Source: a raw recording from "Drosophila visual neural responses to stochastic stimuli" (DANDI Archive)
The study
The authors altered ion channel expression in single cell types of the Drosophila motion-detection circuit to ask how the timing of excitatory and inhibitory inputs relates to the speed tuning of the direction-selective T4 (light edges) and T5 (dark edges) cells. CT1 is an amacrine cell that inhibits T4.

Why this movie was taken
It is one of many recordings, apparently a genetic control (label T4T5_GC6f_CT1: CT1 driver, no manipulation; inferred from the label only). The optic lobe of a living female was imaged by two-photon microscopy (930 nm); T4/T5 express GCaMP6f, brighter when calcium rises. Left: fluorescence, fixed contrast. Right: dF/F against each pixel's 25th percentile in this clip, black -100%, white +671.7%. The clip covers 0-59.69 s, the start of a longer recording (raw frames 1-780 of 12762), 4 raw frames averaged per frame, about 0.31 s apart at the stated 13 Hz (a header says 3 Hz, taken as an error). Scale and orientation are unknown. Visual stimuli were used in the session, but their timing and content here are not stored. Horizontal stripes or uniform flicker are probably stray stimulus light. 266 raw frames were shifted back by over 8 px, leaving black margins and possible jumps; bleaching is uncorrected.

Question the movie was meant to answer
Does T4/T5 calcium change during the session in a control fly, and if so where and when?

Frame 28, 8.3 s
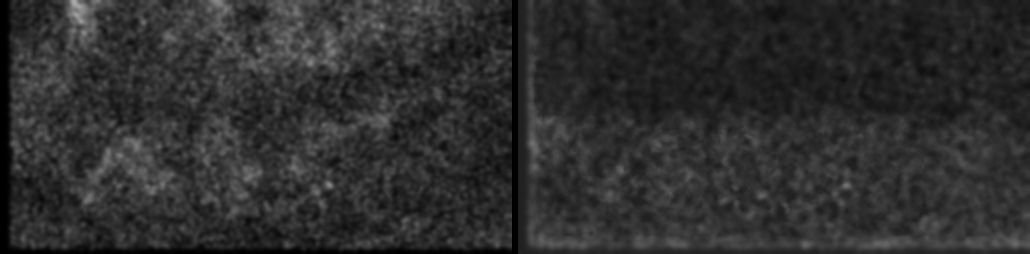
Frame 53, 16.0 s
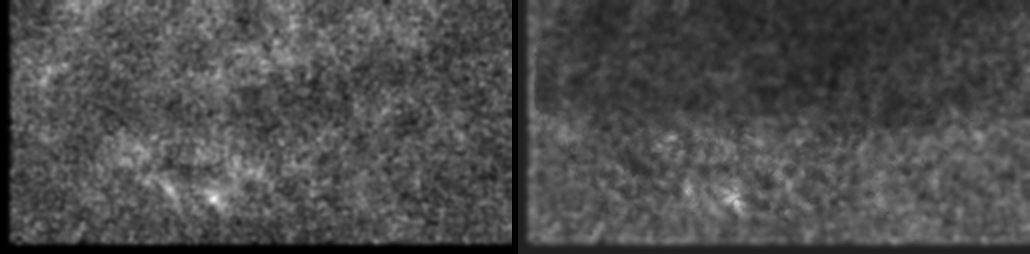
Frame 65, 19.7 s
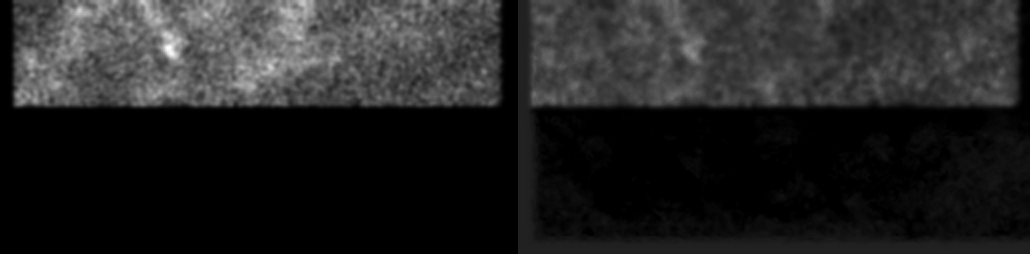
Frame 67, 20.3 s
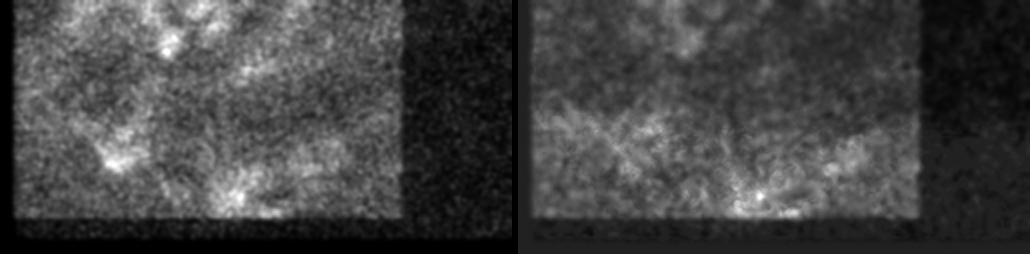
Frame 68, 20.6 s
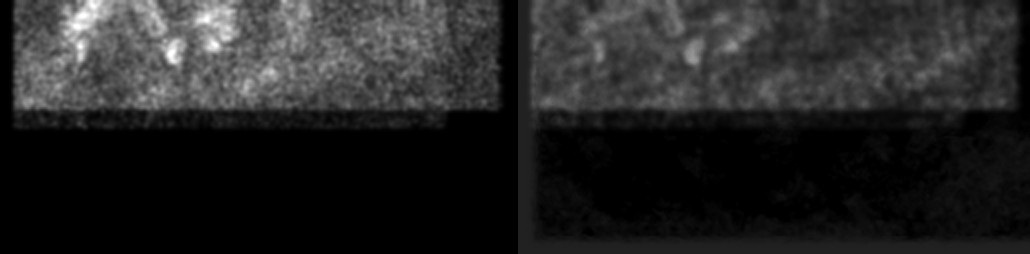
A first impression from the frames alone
Activity makes a hairpin: one row is crossed in one direction, then the second row in the opposite direction, one after the other. Seen: chain at 10.2-10.8 s, V at 11.1 s, near-end group at 11.4-11.7 s, then second-row groups in reverse order until about 13.8 s. The timing constrains the explanation. If the rows were dendrites and terminals of the same cells with mirrored maps, they should light up together with opposite orders. They light up in sequence, with the turnaround at one end. Inference: the rows could be two oppositely tuned lobula plate layers driven by motion one way and then back, or one map folded in the plane and crossed once. Known from other work: lobula plate layers prefer different directions, and some adjacent layers prefer opposite ones. Only one clear hairpin occurs in this clip.

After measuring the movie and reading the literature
Two motion-cell rows answer opposite edge sweeps
In one fly, calcium activity flickers weakly in one row of motion-detecting nerve endings and then runs strongly along a second row; comparison with other flies suggests that the strong run answers a single bright edge moving one way, with the two rows being the already known oppositely tuned layers, while the faint first part, seen once, stays unexplained.

What cannot be tested comes first. There is no stimulus log, and the layers were not mapped. The first leg of the hairpin is two steps in one event: only 2 of 5 strict row-1 patches pass dF 0.4 before frame 38, and the chain stands still for three frames before the V lights. Its direction is therefore not established.

T4 and T5 nerve endings report motion in one direction each and lie in an ordered map of visual space, so a moving edge should light them one after another. The strong second leg does this: 8 of 8 row-2 patches peak left to right in frames 39-45 (rho 0.99, p 0.0005) while row 1 is silent, 0 of 5.

The timetable can be partly inferred. Stray light rises and falls together in the three control flies with the same label (r 0.92-0.94), suggesting bright, dark, bright, dark edges about 12 s apart. In 3 of 5 other flies the order of activity reverses between the two bright periods (rho -0.97, -0.96, -0.81) and the two dark periods (-0.89, -0.92, -0.87). The two tetanus-toxin flies do not show it: one has no reversal, one too few responses. The bright window was narrowed after seeing the data; with a wider one other3 gave 0.03.

In the main fly, row 2 answers the first bright edge (8 of 8 patches, row 1 0 of 5) and row 1 the second (5 of 5, row 2 1 of 8). The dark edges repeat this, 6 of 8 against 1 of 5, then 4 of 5 against 0 of 8. Row 1 runs right to left, though its few patches give only p 0.10. That supports oppositely tuned rows, from one presentation each in one fly. It speaks against a folded map, which should have been crossed in reverse, and the steady rise of stray light speaks against motion forth and back.

Processing could matter in three ways. Averaging four raw frames (0.31 s) could merge or hide steps of the first leg. Motion-shifted frames with lost parts hide its onset at frame 33. The 60 s excerpt leaves one event of each kind. None of these would create the smooth row-2 wave. dF was recomputed from the fluorescence panel, not taken from the display.

Oppositely tuned adjacent layers are established (PMC5582866; PMC8769539). What is left is the weak first leg. An onset response or a local reverse movement is as good an explanation as any. The chain lights again soon after the next brightening, without the V. The source paper could not be opened.

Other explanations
(a) Motion one way and then back within f34-46. For: the literal order. Against: stray light in the main fly rises from 118 (f27) to about 220 (f40-42) and stays flat, with no fall (f44, 142, is a shifted frame), and other2 and other6 show one sweep then. Stray light is not a stimulus log and could miss local motion. About 10%.
(b) One folded map crossed once. Against: with the opposite edge row 2 should run back and then row 1 left to right; instead row 1 runs right to left and 7 of 8 row-2 patches are silent. The row-2 kymograph shows some right-to-left signal in f112-117 (0.7-1.25); strict patches (1 of 8, 0.66) and depth profiles place most of it in row 1. About 5%.
(c) Dendrites and terminals of the same cells with mirrored maps. Against: they should light together; the rows alternate. Below 5%.
(d) First leg only: onset of brightening. For: the chain lights statically again soon after the next onset (f192, 0.73). Against: does not explain V after chain; the V is silent then (0.09). About 40%.
(e) First leg only: local reverse motion (reflection, or fly or brain movement). Untested; about 40%.
(f) Registration or noise. Below 3% for the second leg; about 10% for the first leg's order.

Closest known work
Nearest: PMC5582866 (Haag et al. 2017), opened in passages: T4/T5 project to four lobula plate layers, layer 1 front-to-back, layer 2 back-to-front, 3 upward, 4 downward, highly direction selective within each layer, also for ON and OFF edges. Same: neighbouring compartments with opposite preference. Differs: no wave along two rows described in the passages read.

PMC8769539 (Sci Adv 2022), opened in passages: GCaMP6f in T4/T5 terminals, ON and OFF edges across the full screen, retinotopy, adjacent layers oppositely tuned. Differs: tuning maps, not time order within a trial.

PMC5047565 (PLoS One 2016), opened in passages: direction-specific regions of T4/T5 terminals, gratings. Differs: no time order along a layer in the passages read.

Left as new: only the weak first leg, seen once. PMC7069908 and PMC6338461 seen as search results only.

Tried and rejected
Registration drift. Folded map and mirrored dendrite-terminal pair. Planar direction fits: weak in the main fly's dark 1 and light 2 windows (R2 0.03, 0.12) and with inconsistent angles, so replaced by row patches and rank order. Early-phase test in other flies: insensitive in other2 and other3, where quiet windows pass threshold in 33 and 69 blocks; in other6 only 16 early blocks (quiet 2). It is not counted as absence.

Not possible here: stimulus log, full 13 Hz traces, later frames, receptive-field and direction mapping of each row.

